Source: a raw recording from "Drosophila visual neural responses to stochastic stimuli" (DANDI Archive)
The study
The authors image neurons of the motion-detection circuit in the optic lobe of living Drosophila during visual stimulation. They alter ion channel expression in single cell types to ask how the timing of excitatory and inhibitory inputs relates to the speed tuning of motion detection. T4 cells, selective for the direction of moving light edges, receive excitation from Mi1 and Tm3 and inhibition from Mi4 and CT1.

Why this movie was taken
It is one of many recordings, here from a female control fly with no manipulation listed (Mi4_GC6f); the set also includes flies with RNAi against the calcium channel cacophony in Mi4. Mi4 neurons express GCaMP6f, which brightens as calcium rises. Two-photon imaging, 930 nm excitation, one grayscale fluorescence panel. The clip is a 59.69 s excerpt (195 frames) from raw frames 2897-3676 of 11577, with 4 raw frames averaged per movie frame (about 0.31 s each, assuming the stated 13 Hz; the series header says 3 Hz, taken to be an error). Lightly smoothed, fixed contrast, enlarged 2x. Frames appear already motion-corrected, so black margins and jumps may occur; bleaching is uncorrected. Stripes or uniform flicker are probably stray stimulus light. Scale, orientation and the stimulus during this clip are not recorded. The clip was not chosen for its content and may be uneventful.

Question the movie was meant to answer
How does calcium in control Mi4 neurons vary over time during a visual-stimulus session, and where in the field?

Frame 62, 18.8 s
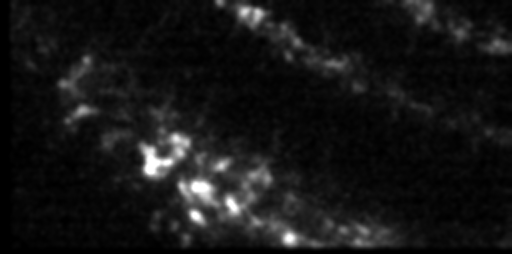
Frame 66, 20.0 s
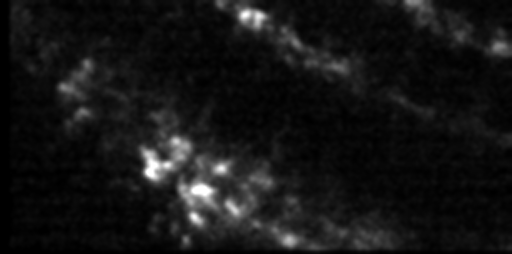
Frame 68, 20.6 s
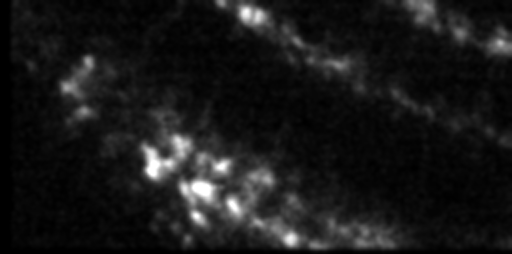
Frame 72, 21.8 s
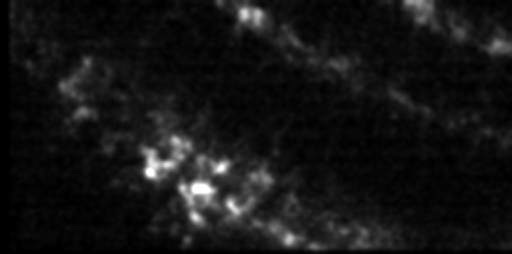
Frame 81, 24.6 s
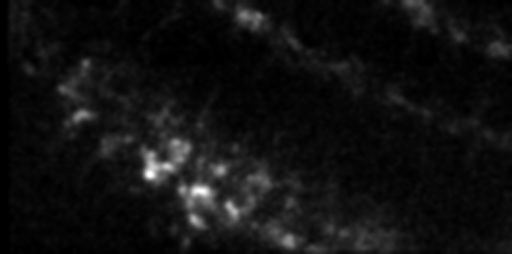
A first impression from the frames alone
One large multi-second Mi4 calcium episode across columns and strands, not repeated in later display cycles. Seen: between 18.5 and 18.8 s the branched clump, horizontal and elongated varicosities and both strands brighten together. The strands reach two to three times their earlier level and return near it by about 25.5 s. Dark tissue between the strands stays dark and most arbors keep their outlines, so stray light and focus explain it poorly. It begins about a second after a return to stripes, but the other returns to stripes are not followed by anything like it. Inference: a state change (movement, arousal, neuromodulation) or different stimulus content on that cycle could depolarize many columns together. Mi4 is usually treated as a local columnar visual neuron, so a field-wide event would matter for the inhibition it gives T4.

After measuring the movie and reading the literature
One shared calcium surge across fly visual neurons
In one fly, 8 of 9 measured parts of the Mi4 vision neurons brightened together for about five seconds on one of five display cycles, while the picture shifted slightly; whether the fly moved or became aroused was not recorded.

What cannot be settled comes first. Naming the cause needs a behaviour record, the stimulus log and a calcium-insensitive marker. None exists here, and this is one event in one of six movies.

What is seen is clear. Mi4 neurons are inhibitory columnar inputs to the motion detector T4. For most of the minute their arbors behave individually: the paired varicosity rises at 5 of 5 stripe onsets, while the lower left arbor falls at 5 of 5. At the onset near 18 s, 8 of 9 measured regions brighten together, peak near 19 and 20.9 s, and decay with fitted time constants of 1.2-1.6 s. The beaded strand reaches four times its usual level, against 1.6 at most elsewhere in the clip. Two thirds of 164 tissue blocks take part. None of the other 4 onsets, and none of 5 other flies' clips, shows this. The ninth region, the lower left arbor, keeps its usual fall.

The first reader missed that the whole image shifts rightward by up to three displayed pixels as the rise begins. That fits a moving fly, and so a change of state. It also invites the suspicion that the brain moved in depth. Against that, strand widths are ordinary, two of five regions keep a fully typical pattern, and the rise is uneven, from slightly negative to about twofold. For it, two other regions match their usual pattern less well than any comparison block, a third is near its minimum, and two of three thin neurites brighten too. Other shifts as large bring no strand rise in 9 of 9 runs, but only one frame shares the direction and none is sustained, so that test is weak. Nor do shift and brightness follow each other closely: brightness nearly peaks a frame before the shift, and the second peak comes when the shift is small.

An unusual stimulus cycle is the strongest rival, since the surge begins at a stripe onset and its map partly resembles those of other cycles (0.30-0.59). It leaves the shift unexplained. I put a state change at about half, a different stimulus at a quarter and depth movement at 15%.

Averaging four raw frames cannot create the rise but blurs the order of shift and rise; the excerpt is about 7% of the recording, so rarity is unknown. Walking-linked brain-wide activity is published (PMC10168698, PMC6395010). A likely closer Mi4 paper, Strother 2018, could not be opened, nor could the source paper. I rate this an unreplicated example of a probably known kind. The deciding check is to register all 11577 raw frames and test strand calcium against every sustained shift and the stimulus log.

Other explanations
1) A different stimulus on that cycle, about 25%. For: starts about 0.5 s after stripe onset and lies within the stripe epoch; the event map correlates 0.30-0.59 with the on-maps of the other four cycles; pair and lower left arbor change in their usual direction. Against: no account of the image shift; the other 4 onsets have median block changes of -0.02 to -0.10, against +0.29; stripe contrast is not obviously unusual. No stimulus log.
2) Axial movement bringing brighter planes into focus, about 15%. For: coincident shift; pattern match to the rest of the clip is below all comparison blocks in 2 of 5 regions (clump row 0.954 vs minimum 0.967; right strand 0.962 vs 0.972) and near the minimum in a third (left 0.889 vs 0.881); 2 of 3 thin neurites brighten (59.7>107.8, 25.4>40.4; third 30.7>35.6), which calcium or focus would both give. Against: beaded strand and top-right match normally (0.994, 0.985); strand widths are ordinary (7.29 in a range 7.11-7.56; 6.32 in 5.77-6.82; 24 comparison blocks); the lower left arbor keeps its usual course; seconds-long decay. Not excludable in one plane.
3) Spontaneous shared activity unrelated to movement or stimulus, about 8%: cannot be separated from the above.
4) Stray light, laser or gain change, about 2%: dark tissue changes little, fractional changes run from -0.13 to +1.92.

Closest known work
NEAREST OPENED: PMC10168698 (passages read): walking-linked brain-wide activity, including GABAergic and octopaminergic classes and an octopamine component joining optic lobe to periesophageal neuropil. Same: activity rising together with behaviour. Different: not Mi4, and behaviour was measured. Left as new: only a single-cell-type, arbor-level example without behaviour.
PMC6395010 (passages read): brain-wide rise in walking, not grooming; pan-neuronal or broad drivers.
PMC8371135 (passages read): octopamine agonist sharpens Tm9 receptive fields; different cell; cites Strother 2018 for octopamine modulation of T4/T5 and their medulla inputs.
PMC9651947 (passages read): shared gain in visual projection neurons, negatively related to walking; later stage, opposite sign.
PMC7485980 (passages read): serotonin raises L2 basal calcium.
PMC13211874, PMC8891015 (passages read): Mi4's place in the T4 circuit; nothing on shared events.
PROBABLY NEAREST OF ALL, NOT OPENED: Strother et al. 2018 PNAS, PMC5776785 (a check failed; title). I recall state-dependent baseline and tuning changes in T4 inputs, strongest in Mi4; recollection, a lead only.

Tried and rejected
Stray light: rejected. Lateral displacement across fixed regions: rejected, the rise survives registration. Strand defocus: not supported, widths ordinary. Simple jitter: the one-frame rises are more uniform. First reader's implied all-arbor rise: corrected to 8 of 9. 'Each stimulus cycle gives nothing similar': corrected, the pair responds at 5 of 5 onsets. My own claim that other shifts rule out a movement artefact: weakened, because only 1 outside frame shares the direction. My 'leftward': corrected to rightward.
PROCESSING. Each frame averages 4 raw frames (0.31 s), with 1 px smoothing and fixed contrast, which cannot create a doubling over seconds but hides the order of shift and rise below 0.31 s. Stored frames are already motion-corrected, so the seen shift is a residual and the true movement is unknown. The minute is about 7% of the recording (780 of 11577 raw frames), so 'one event' describes the excerpt only. It is a single optical plane, so depth is unmeasured.

